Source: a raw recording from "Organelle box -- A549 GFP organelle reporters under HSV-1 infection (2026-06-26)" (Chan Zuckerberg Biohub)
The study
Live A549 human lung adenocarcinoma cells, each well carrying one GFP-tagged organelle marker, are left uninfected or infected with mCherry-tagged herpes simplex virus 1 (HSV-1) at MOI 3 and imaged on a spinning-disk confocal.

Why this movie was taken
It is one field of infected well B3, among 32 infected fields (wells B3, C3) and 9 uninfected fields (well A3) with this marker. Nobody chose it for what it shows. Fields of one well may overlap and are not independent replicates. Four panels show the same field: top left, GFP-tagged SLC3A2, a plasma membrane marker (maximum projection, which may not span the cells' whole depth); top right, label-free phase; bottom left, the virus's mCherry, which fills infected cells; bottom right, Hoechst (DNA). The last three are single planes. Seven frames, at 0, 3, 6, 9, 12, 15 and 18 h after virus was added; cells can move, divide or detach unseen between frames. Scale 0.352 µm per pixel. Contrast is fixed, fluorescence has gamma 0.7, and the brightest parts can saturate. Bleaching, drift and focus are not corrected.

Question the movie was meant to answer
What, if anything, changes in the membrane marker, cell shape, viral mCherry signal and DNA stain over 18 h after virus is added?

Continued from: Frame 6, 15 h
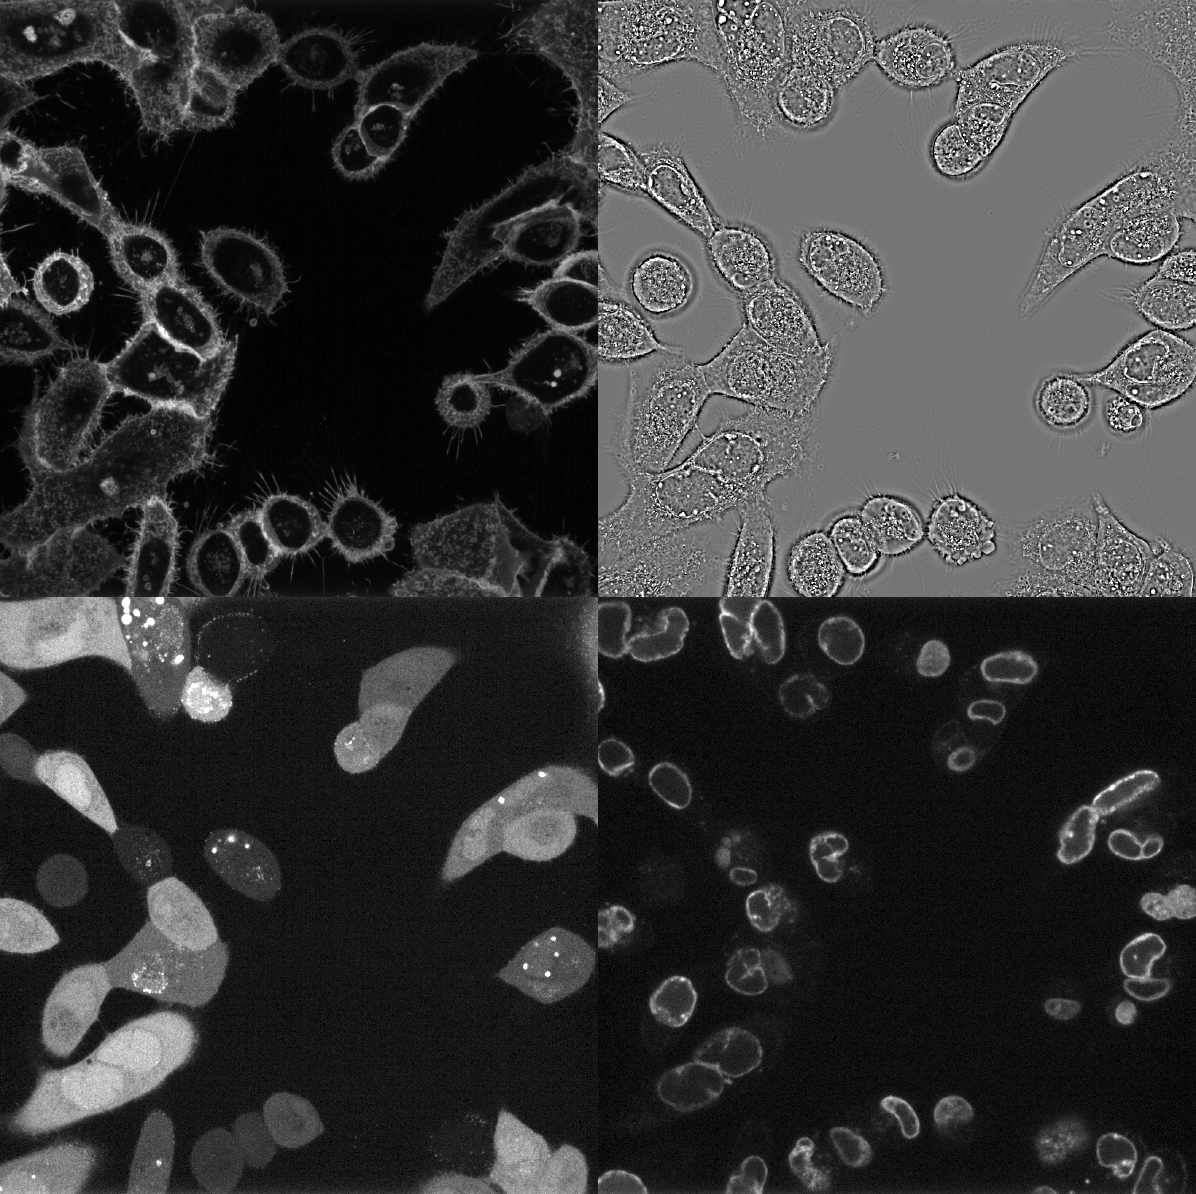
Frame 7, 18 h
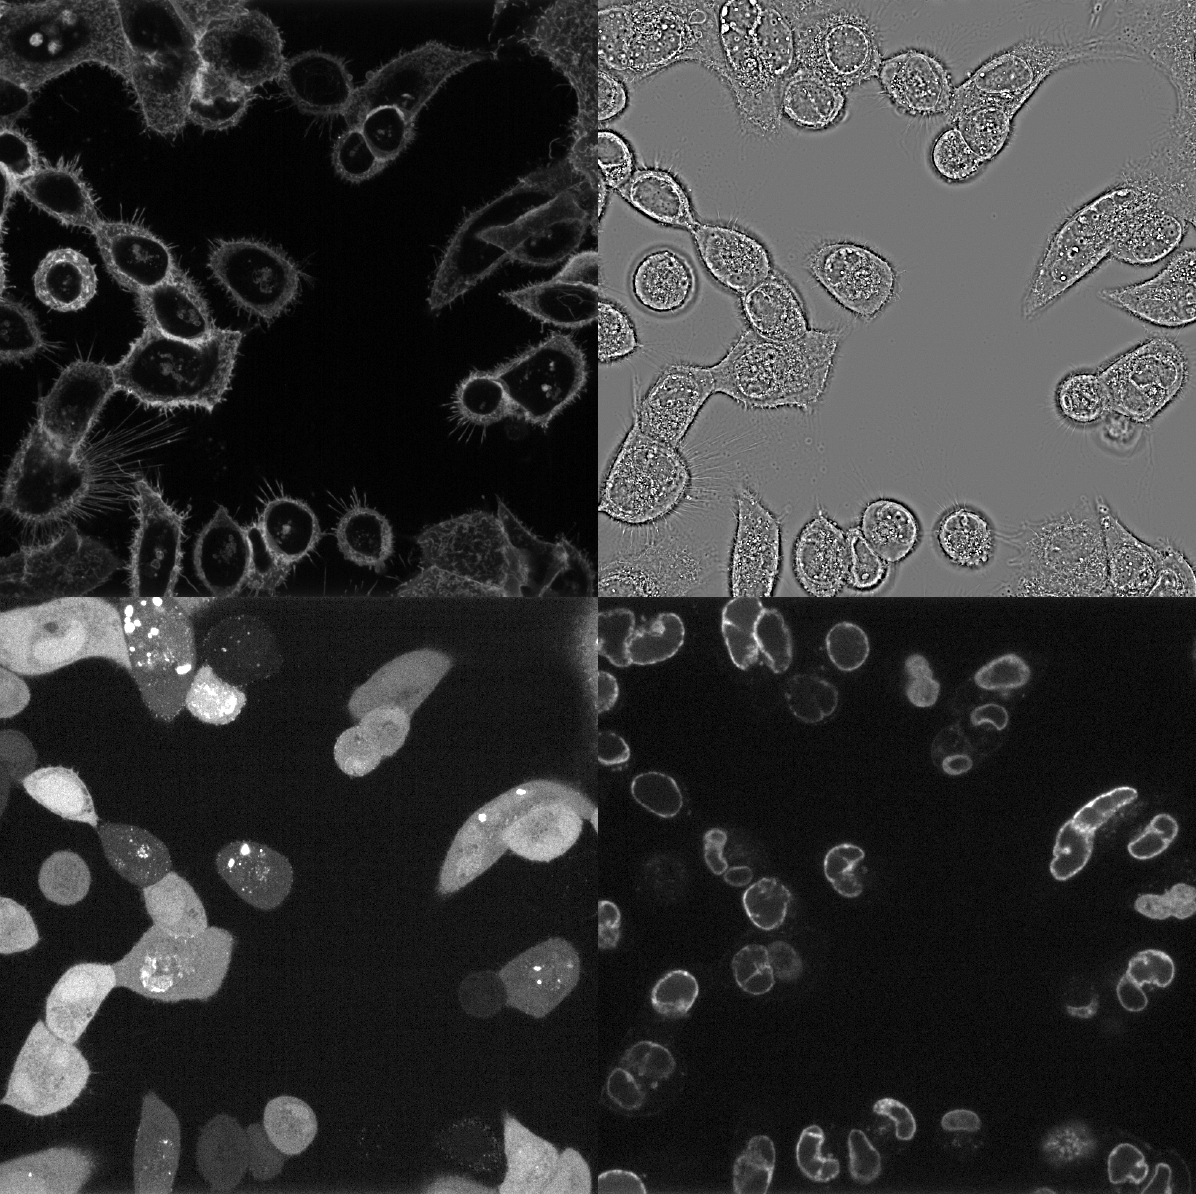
One of the most advanced cells is now losing its spread shape while keeping its contents. The lower-left binucleate cell has drawn into a compact body, leaving a fan of long, SLC3A2-coated retraction fibres where its sheet had been. Its two rimmed nuclei have shrunk and stay separate, so this is not mitotic rounding, and mCherry still fills it, so it is contraction, probably with weakened adhesion, rather than lysis. The crescent-shaped cell at the right stays spread.

Slower cells keep progressing: the isolated round cell brightens, and the small round cell at the right now shows faint mCherry. Beside that cell, a small body has blurred in phase and its DNA has left the plane, probably because it is lifting off. The dot-outlined upper cell now has weak internal mCherry and only scattered dots, so it is likely infected itself, although the dots' origin stays open.

In the central polygon, the nuclear grains have merged into larger patches, while its second nucleus remains textured. Some cells, including one that has respread at the right, still lack reporter. SLC3A2 remains at surfaces, now about two fifths dimmer than at 0 h, and cells cover about 44% of the field against 66% then. Uninfected fields have instead filled in, kept their SLC3A2 and carried on dividing.

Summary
HSV-1 reprograms these A549 cells in steps, and each cell runs on its own clock. At 0 h spread islands show SLC3A2 at surfaces and contacts, with no mCherry. By 3 h edges retract and contacts open into fibre-bridged gaps, before most cells show reporter. At 6 h one cell fills with mCherry while most stay blank; by 9 h expression is widespread. Chromatin moves to rims around cleared nuclear interiors, first in one cell at 3 h and in about a fifth of nuclei at 6 h, as expected if replication compartments expand; most positive cells look rimmed by 15 h. Some mCherry gathers into nuclear grains at 12 h, then larger spots or patches by 15–18 h. Surface SLC3A2 fades, clearly from 12 h. Cells contract and respread without lysing widely; the lower-left binucleate cell collapses onto retraction fibres at 18 h. A few remain reporter-negative.

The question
All four readouts change, and the uninfected fields do not change in the same way. Viral mCherry rises from background at 0 h to strong, uneven expression at 9–18 h; uninfected cells show none. DNA goes from filled, textured nuclei to rims, clumps and small rings, whereas rimmed nuclei are essentially absent in three uninfected fields. Cells retract, round and loosen from 3 h: they cover about 66% of the field at 0 h and 44% at 18 h, while uninfected fields fill to over 95%. Shape still tracks reporter poorly cell by cell. SLC3A2 stays at surfaces, but its brightest membrane dims by about 40% by 18 h and free edges by about a third. Two other infected fields, including one from a second well, dim similarly, and uninfected fields show no sustained fall, so bleaching alone is an unlikely explanation. Hollow rings probably reflect taller cells exceeding the imaged depth; fading at in-focus edges is harder to explain that way, although changed cell height may contribute. Cell division also seems to stop: nuclei stay at about 30 with no mitotic figures, while uninfected fields rise from 23 to 47, 19 to 30 and 25 to 40, with mitoses visible. The controls come from one well whose mock treatment is not described, so effects of the inoculum other than infection are not excluded.

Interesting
1. The right-hand crescent may be a syncytium. Two separately outlined cells at 6 h appear as one body at 9 h, with equal mCherry along its length and two nuclei that later both hollow. Moderate confidence; overlap or replacement is possible. The central polygon is weaker, since its second nucleus stays textured. Test with frequent 3D imaging, mixed cytoplasmic labels and a fusion-defective gB mutant.

2. SLC3A2 fades at the surface while internal patches become plainer at 15–18 h. Removal from the surface, reduced synthesis or retention could each contribute. HSV-1 is known to remove selected surface proteins through pUL56 (PMC7539533), though whether SLC3A2 is among them was not established here. CD98 heavy chain is recruited to the nuclear membrane and aids nuclear egress (PMC8146395), but these are irregular patches, with no clear nuclear ring. High confidence in the fading, low in cause. Test with surface labelling, z-stacks, lamin, endosome and Golgi markers.

3. One top cell holds large, bright mCherry bodies from 6 h, when its cytoplasm is faint, and bright inclusions in phase from about 9 h. They could be lysosomes concentrating degradation-resistant mCherry, engulfed material or aggregates of tagged viral protein; some tagged VP26 capsid proteins aggregate in nuclei (PMC3432071), but the tag here is unstated. Low confidence in origin. Test with LAMP1, bafilomycin and mixed infected/uninfected cultures.

